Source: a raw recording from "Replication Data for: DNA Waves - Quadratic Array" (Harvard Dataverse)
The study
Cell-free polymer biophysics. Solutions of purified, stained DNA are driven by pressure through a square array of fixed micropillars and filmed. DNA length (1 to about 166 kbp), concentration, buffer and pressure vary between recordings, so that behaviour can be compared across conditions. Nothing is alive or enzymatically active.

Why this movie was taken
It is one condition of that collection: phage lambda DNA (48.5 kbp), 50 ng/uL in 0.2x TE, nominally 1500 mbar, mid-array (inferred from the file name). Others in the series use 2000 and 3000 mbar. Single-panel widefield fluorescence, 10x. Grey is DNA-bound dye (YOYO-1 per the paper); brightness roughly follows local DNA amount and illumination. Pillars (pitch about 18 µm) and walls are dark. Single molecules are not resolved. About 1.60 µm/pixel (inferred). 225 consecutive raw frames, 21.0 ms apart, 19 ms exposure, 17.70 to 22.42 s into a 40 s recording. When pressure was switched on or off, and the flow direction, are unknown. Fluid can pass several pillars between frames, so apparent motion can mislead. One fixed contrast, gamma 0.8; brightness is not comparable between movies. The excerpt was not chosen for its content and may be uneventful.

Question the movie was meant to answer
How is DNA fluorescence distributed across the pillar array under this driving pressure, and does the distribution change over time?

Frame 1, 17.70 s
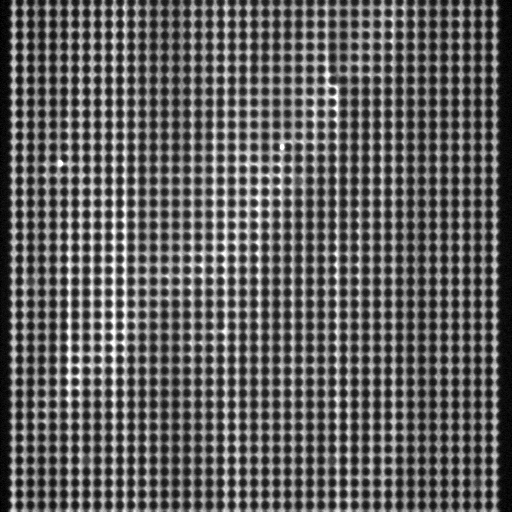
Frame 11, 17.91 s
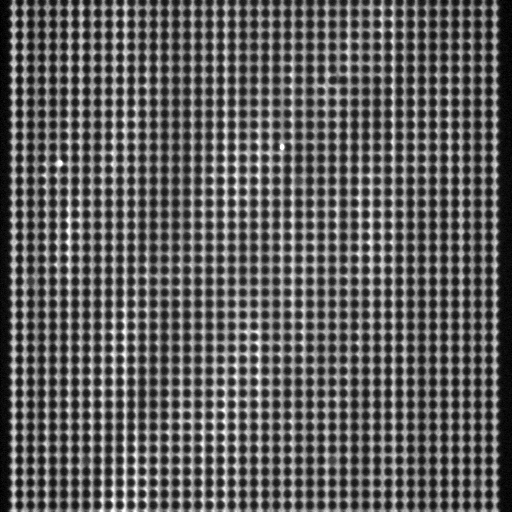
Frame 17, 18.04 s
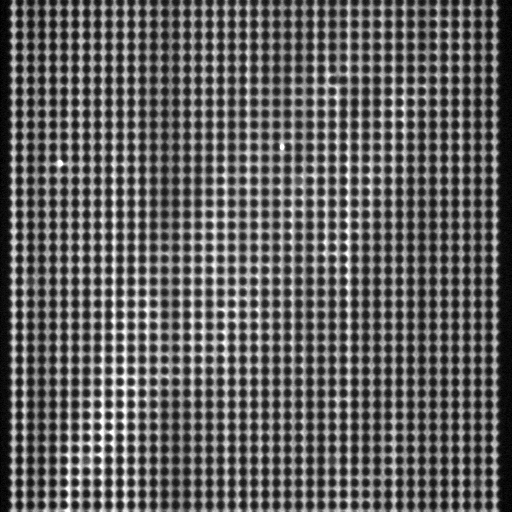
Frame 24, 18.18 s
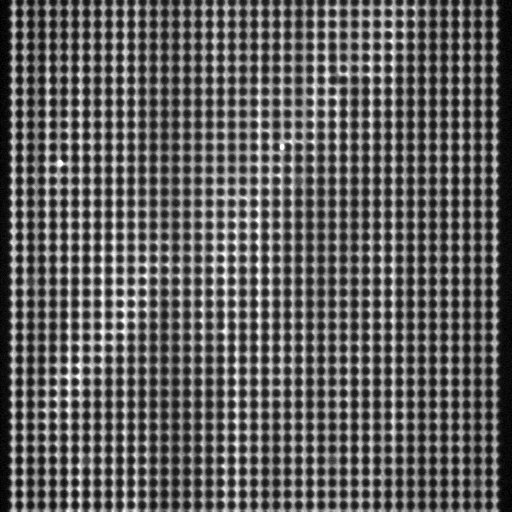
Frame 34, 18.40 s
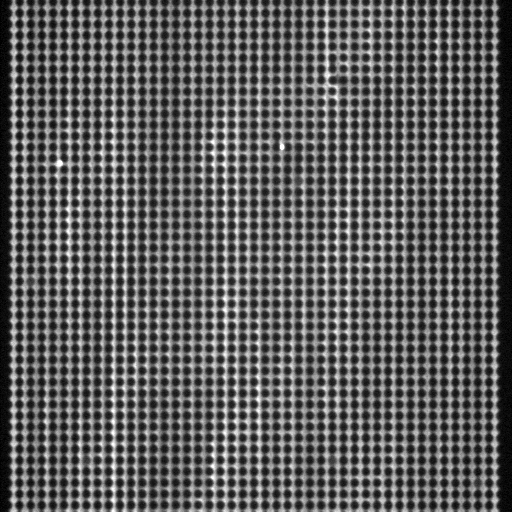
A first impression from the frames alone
The DNA-poor strip recurs in the same columns, although the waves move. Seen: a dark strip of a few columns separates the two DNA-rich groups at nearly the same lateral position at about 17.83, 18.18, 18.67, 19.18, 20.25, 21.07, 21.60 and 22.42 s. It partly fills when diagonals complete. The notes explain it anew for each wave by local focusing, but a focusing flow alone need not choose the same columns. Inference: the strip may be the wake of an upstream blockage outside the field, or a standing lateral structure that divides the array into separate streams.

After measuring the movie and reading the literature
DNA waves cross a fixed DNA-poor lane
As DNA solution streams through a forest of tiny pillars, one lane about five pillar gaps wide stays short of DNA in the same place while bright DNA waves sweep across it, and the lane almost disappears in the one recording made at the highest pressure.

What could not be tested comes first: no upstream field, dye-only control or return to low pressure exists among the movies offered, so the origin of the lane is inferred. All evidence is from one field of one device at three pressures.

The DNA-poor strip is real and fixed. At 1500 mbar it is darker than both neighbouring bright groups in 225 of 225 frames, at 0.84 of their level. Its minimum stays within columns 14.8-15.4, and it is about five columns (90 um) wide. It is the deepest of several dips, not the only one. Averaging did not create it, since it is present frame by frame. Display gamma and clipping change its depth (0.84 to 0.92), not its sign. Whether it outlasts the 4.7 s excerpt is unknown.

It is not mainly optical. In the same field the ratio is 0.883 at 2000 mbar and 0.976 at 3000 mbar.

Waves pass over it. Of 8 wave peaks in the strip, 7 follow a peak on the right and precede one on the left, against 2.3 expected by chance; the strip is still darker than its flanks at all 8. The reader's idea of separate streams is therefore not supported, though DNA exchange was not measured.

Fine streaks move up the image at roughly 11-13 mm/s, about ten times faster than the waves, so fluid enters at the bottom. The strip has full depth there (0.852) and at the exit (0.856). It is inherited from upstream of the field, above which all obvious in-field defects lie. An upstream blockage, the reader's other idea, is one way to get this and cannot be seen.

Why it fades at 3000 mbar is unknown. Larger waves go with a shallower strip within that movie (rho 0.27), but not within the 1500 or 2000 mbar movies. The left bright lane also dims, so lanes were rearranged, not only blurred. Pressure is confounded with time and changing debris.

The source paper could not be read. The nearest paper opened, from the same group and a very similar device, says vertical stripes most likely come from sample fluctuations and focusing in the inlet channels (PMC10893274). That ordinary explanation fits. The paper also says long averages of the quadratic array show no pattern. Here shorter averages do at two pressures, in a more dilute, lower-salt solution: a modest extension, not a contradiction. Lanes made by the elastic flow itself remain possible, because waves already enter with the fluid.

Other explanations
1. Uneven illumination or gap size: about 0.03 as main cause. Same field, yet 0.842 becomes 0.976; dividing by the 3000 mbar movie leaves 0.858. That movie is not a true flat field. A small static part (about 15% of the depth) is allowed by the residual dip at column 15.
2. Wake of one specific upstream blockage (reader's first idea): about 0.2, a sub-case of the upstream origin. Compatible, but nothing upstream is visible.
3. Standing structure dividing the array into separate streams (reader's second idea): about 0.07. Against: 7 of 8 wave peaks cross in order, and adjacent-column correlation is 0.52-0.59 in the strip against 0.54-0.64 just left of it. The same measure falls to 0.43 at a right-hand step at 2000 mbar, so it can detect a break. DNA exchange itself was not measured.
4. Waves or elastic flow further upstream create the lanes: about 0.25. Not excluded: waves already enter at the bottom edge, and the weak-wave top rows are downstream of the strong-wave region, so equal depth there is no test. Lanes changing position with pressure fits this as well as a changed inlet profile. Against: nearly lost in the movie with the largest waves.
5. Wake of a visible in-field defect: about 0.02; the strip is present upstream of them.

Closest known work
Nearest: PMC10893274 (opened). Same: quadratic array of about 18 um pitch, about 800 um wide, YOYO-1 lambda DNA, travelling waves; vertical stripes noted and attributed to inlet focusing and sample fluctuations. Differs: 400 ug/mL in 5x TE; stripes noted at lower velocity and in the disordered array. It says averages of the quadratic array over enough time 'will not produce any pattern' (30 s averages); here 4.7 s averages do at 1500 and 2000 mbar. It reports persistent low-DNA regions that return after pressure cycling, in the disordered array only. Left as new: one field where such a stripe persists under travelling waves at two pressures.
PMC10603618 (opened). Same: DNA waves in pillar arrays; inlet-generated instabilities that cause no lateral transport and dissipate downstream. Differs: triangular pillars, 36 um pitch; no fixed DNA-poor lane in the passages read.
PMC9852286, PMC11857106, PMC9709659: search hits, not opened.

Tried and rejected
Illumination or gap artefact (strip stays after dividing by the 3000 mbar movie). Gamma and clipping (sign holds, depth shrinks). Separate streams (no break in correlation or wave crossing). In-field defect wake (strip already present at entry). Wander (none at 1500 mbar; about 0.6 column shift at 2000 mbar). Withdrawn: using the weak-wave top rows as evidence that waves do not make the strip, because those rows are downstream. Within-movie mixing test: no relation at 1500 or 2000 mbar. The first streak test was dominated by zero-lag signal and was repeated after mean removal; streak speed at 3000 mbar could not be read.

